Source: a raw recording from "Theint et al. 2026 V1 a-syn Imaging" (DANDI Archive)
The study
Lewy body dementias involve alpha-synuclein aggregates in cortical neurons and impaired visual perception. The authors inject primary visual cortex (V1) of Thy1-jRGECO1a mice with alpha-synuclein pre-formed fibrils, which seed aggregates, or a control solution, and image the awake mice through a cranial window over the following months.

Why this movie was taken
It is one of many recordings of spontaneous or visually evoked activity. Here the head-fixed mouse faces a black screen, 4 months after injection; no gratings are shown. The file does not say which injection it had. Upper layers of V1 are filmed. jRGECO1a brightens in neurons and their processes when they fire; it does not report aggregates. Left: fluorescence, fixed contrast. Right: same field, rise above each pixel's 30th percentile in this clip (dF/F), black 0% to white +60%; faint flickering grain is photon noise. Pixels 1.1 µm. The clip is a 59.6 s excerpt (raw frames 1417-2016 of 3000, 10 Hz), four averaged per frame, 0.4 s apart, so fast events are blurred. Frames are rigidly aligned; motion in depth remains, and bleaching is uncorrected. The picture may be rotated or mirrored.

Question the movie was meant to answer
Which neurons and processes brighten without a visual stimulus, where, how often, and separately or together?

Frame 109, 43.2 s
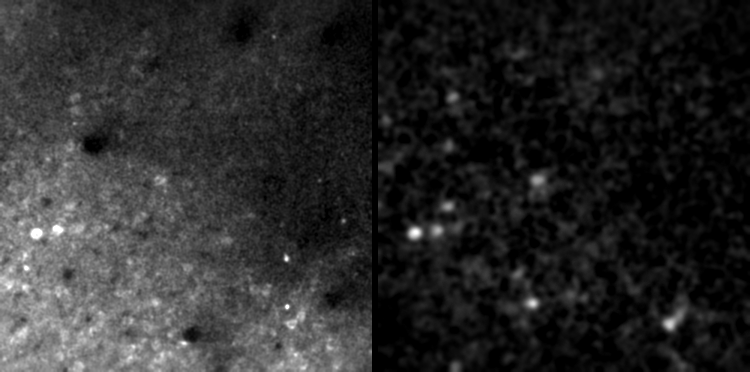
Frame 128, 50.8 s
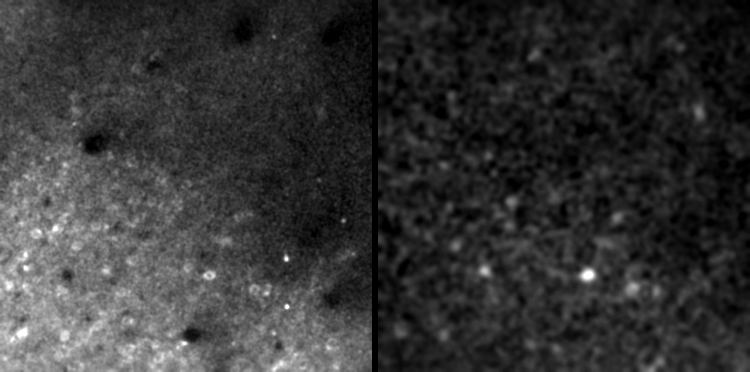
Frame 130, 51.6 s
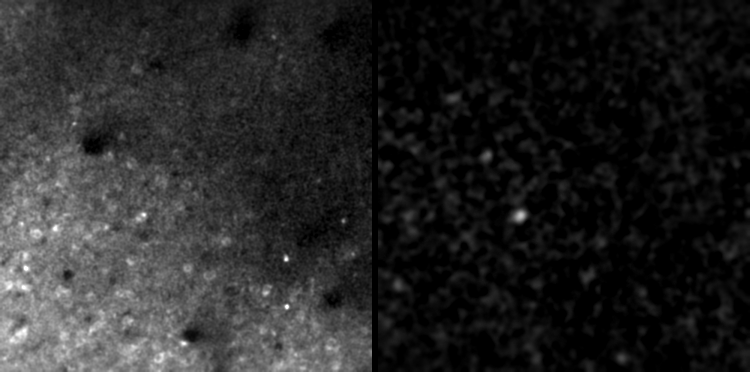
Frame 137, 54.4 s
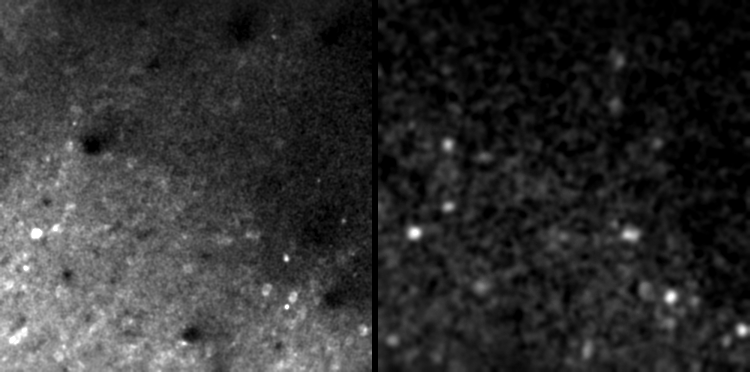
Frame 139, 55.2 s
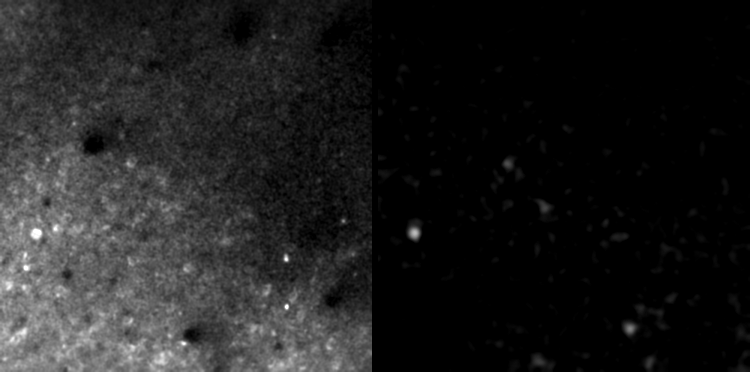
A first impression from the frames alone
Cells that fired separately over the preceding ~16 s light up together as a row at the end. Seen: at 59.6 s at least four cells in a short diagonal row are raised together with little neuropil rise. Comparing close-ups, the first cell (beside the vessel) also appears at 45.6, 47.6 and weakly at 51.6 s. The second appears at 49.2 s and weakly at 52.4 and 55.2 s. The third matches the mid-field cell of 43.2 s. They were thus not a fixed ensemble earlier, yet they combine at the end. The left burster is active with the third cell at 43.2 s and with the row at 59.6 s. Inference: these cells may share input that usually recruits only one or two at a time. Alternatives are chance among frequently active cells, or motion along the vessel edge. The notes describe the row but do not trace its members.

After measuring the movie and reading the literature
Four neighbouring neurons brighten together once, possibly coincidence
In the last frame of a one-minute recording, four nearby brain cells that had mostly been active at different times brighten together in a line; this happens once, shuffled activity often gives an equally striking line somewhere in the movie, and the clip ends there, so it does not show that the cells share an input.

First, the limits. The claim needs repeats of the row in the full 3000 frames at 10 Hz, the order of the cells within the event, and a record of behaviour. None can be run here. The clip is a 600-frame excerpt that ends on the event.

The event itself is real, in 1 of 150 frames. At 59.6 s four ring-shaped cell bodies in a line from the left vessel brighten by 67, 33, 30 and 20% over local neuropil, 6 to 13 times the noise. Two of them, and the left burster, had begun to rise 0.4 s earlier. Registration, static bright points and vessels are unchanged. "Together" means within one 0.4 s averaged frame; averaging could merge events that were not simultaneous.

The described history holds for three of four cells: the first at 45.6, 47.6 and 51.6 s, the second near 49.2 s, the third at 43.2 s with the burster. The fourth was silent after 35.2 s. Before the last two frames, two or more were on together in one frame, against two expected, so they were not a standing ensemble.

Does one joint event imply shared input? Some results favour it. These four cells, chosen afterwards, would all coincide with p 0.0016. In frame 150 alone such a row has p 0.01. This movie's best rows score above chance (p 0.03 with active counts kept, 0.015 with shifted traces), and it has slightly more nearby co-active pairs than chance (p 0.01). Others do not. The frame and cells were picked because they were striking: an equal row appears somewhere in 71% of count-matched and 39% of shifted surrogates, though 24 and 10% at the strictest threshold. Row frames number 3 against 2.0 and 0.8 (p 0.35 and 0.075). None of the five other movies exceeds the count-matched rate; one, mouse 285, exceeds the shifted rate (p 0.03). The test detects three planted rows but not one, so it cannot settle a single event.

Counts of active cells vary more than independent traces would in 6 of 6 movies, as arousal or movement could cause, but neither was recorded. Frame 150 has 11 active cells; 45 frames have more.

The nearest paper opened, PMC8376248, already describes spontaneous co-active groups, some transient, in layer 2/3 of awake mouse V1. What is left as new is one unrepeated four-cell event. The source paper could not be opened, so whether it analyses coincidence is unknown.

Verdict: observation confirmed; the shared-input cause is untested and cannot be told from coincidence, which I judge more likely (about 60%).

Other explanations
1. Shared transient input or a flexible local ensemble (about 27%). For: A, C and E begin rising in the same 0.4 s frame; the higher-than-chance row scores above; this movie has more nearby co-active pairs than chance (695 against 632±25, p 0.01; 688 against 627 without the last two frames, p 0.005). Against: A-D joined in 1 of 150 frames and were independent before it; nearby-pair excess is not significant in 5 of 5 other movies (p 0.07-0.56); mean pair correlation does not fall with distance.

2. Population-wide state change, such as movement or arousal, recruiting scattered cells (about 10%). For: active-cell counts vary more than in shifted traces in 6 of 6 movies (this one 28.7 against 8.6); E, F and I also rise at 59.6 s. Against: frame 150 is ordinary in count and 79 frames are brighter overall. Behaviour is not recorded.

3. Motion in depth or vessel-edge motion (about 3%). Against: static points, vessel size and registration unchanged. Not excluded for history: B was on at 33.2-33.6 s, and B and D at 34.8-35.2 s, just after a global dip at 32-33 s; the residual map at 33.2-34 s correlates +0.21 with that of frame 150 (other frames -0.11 to -0.01), probably in part because B is bright in both.

4. A line imposed by anatomy: the row (23 degrees) roughly follows the bright-dim border (equal-brightness lines at 1, 9, 25 and 57 degrees). This could give the shape, not the timing; inferred.

Processing: averaging four raw frames can merge events up to 0.4 s apart, so 'together' means only within that bin; the end of the excerpt hides decay and repeats. Ring shapes appear in the fluorescence panel too, so the dF/F display did not create the cells.

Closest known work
Nearest: PMC8376248 (opened), layer 2/3 mouse V1, awake, spontaneous and evoked. Same: co-active groups in spontaneous activity, some transient across sessions, under 20% of neurons shared between stable ensembles, circular-shift tests of coactivity. Differs: ensembles come from recurring coactivity, not one frame; GCaMP6; no straight rows. Left as new: only one unrepeated four-cell event.

PMC4974656 (opened): nearby mouse V1 neurons have weakly similar tuning, length constant about 38 µm. Same: a reason why nearby cells could share input. Differs: visual tuning, not spontaneous coincidence.

PMC8643497 (opened): fibril-seeded mice, somatosensory cortex; pair correlation raised during whisking, not while stationary. Differs: area, striatal seeding, group comparison; the injection of this mouse is unknown.

PMC12324519 (source): could not be opened.

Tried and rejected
The first detector ran out of memory. Detectors in checks missed cell C (nearest detection 14 px away), so the frame-150 row result and four-cell test of a check, the local maximum of a check and the quartet score of a check were set aside. A check's first row count (5 frames with a row of four or more against 1.5 count-matched and 0.6 shifted) also went against chance; it used looser alignment and a detector without C. Checks use a disc-minus-ring detector that recovers all four cells.

A check used 60 surrogates; a check repeats it with 200 for this movie, three thresholds and the gratings movie. It is the version relied on. Differences: a check gave 63 and 33% for an equal row anywhere, a check gives 71 and 39%.

Positive controls: planting 1, 3 or 5 rows raised row frames from 3 to 4, 6 and 8 (count-matched p 0.14, 0.015, 0.005), so the test finds three added rows but cannot judge one. Planted local quartets also raised nearby-pair counts, although 5 hardly moved local-group frames (19 to 20). An observed 19 frames with a local group of five or more against 14.2 (p 0.05) is a further weak result for local clustering in this movie.

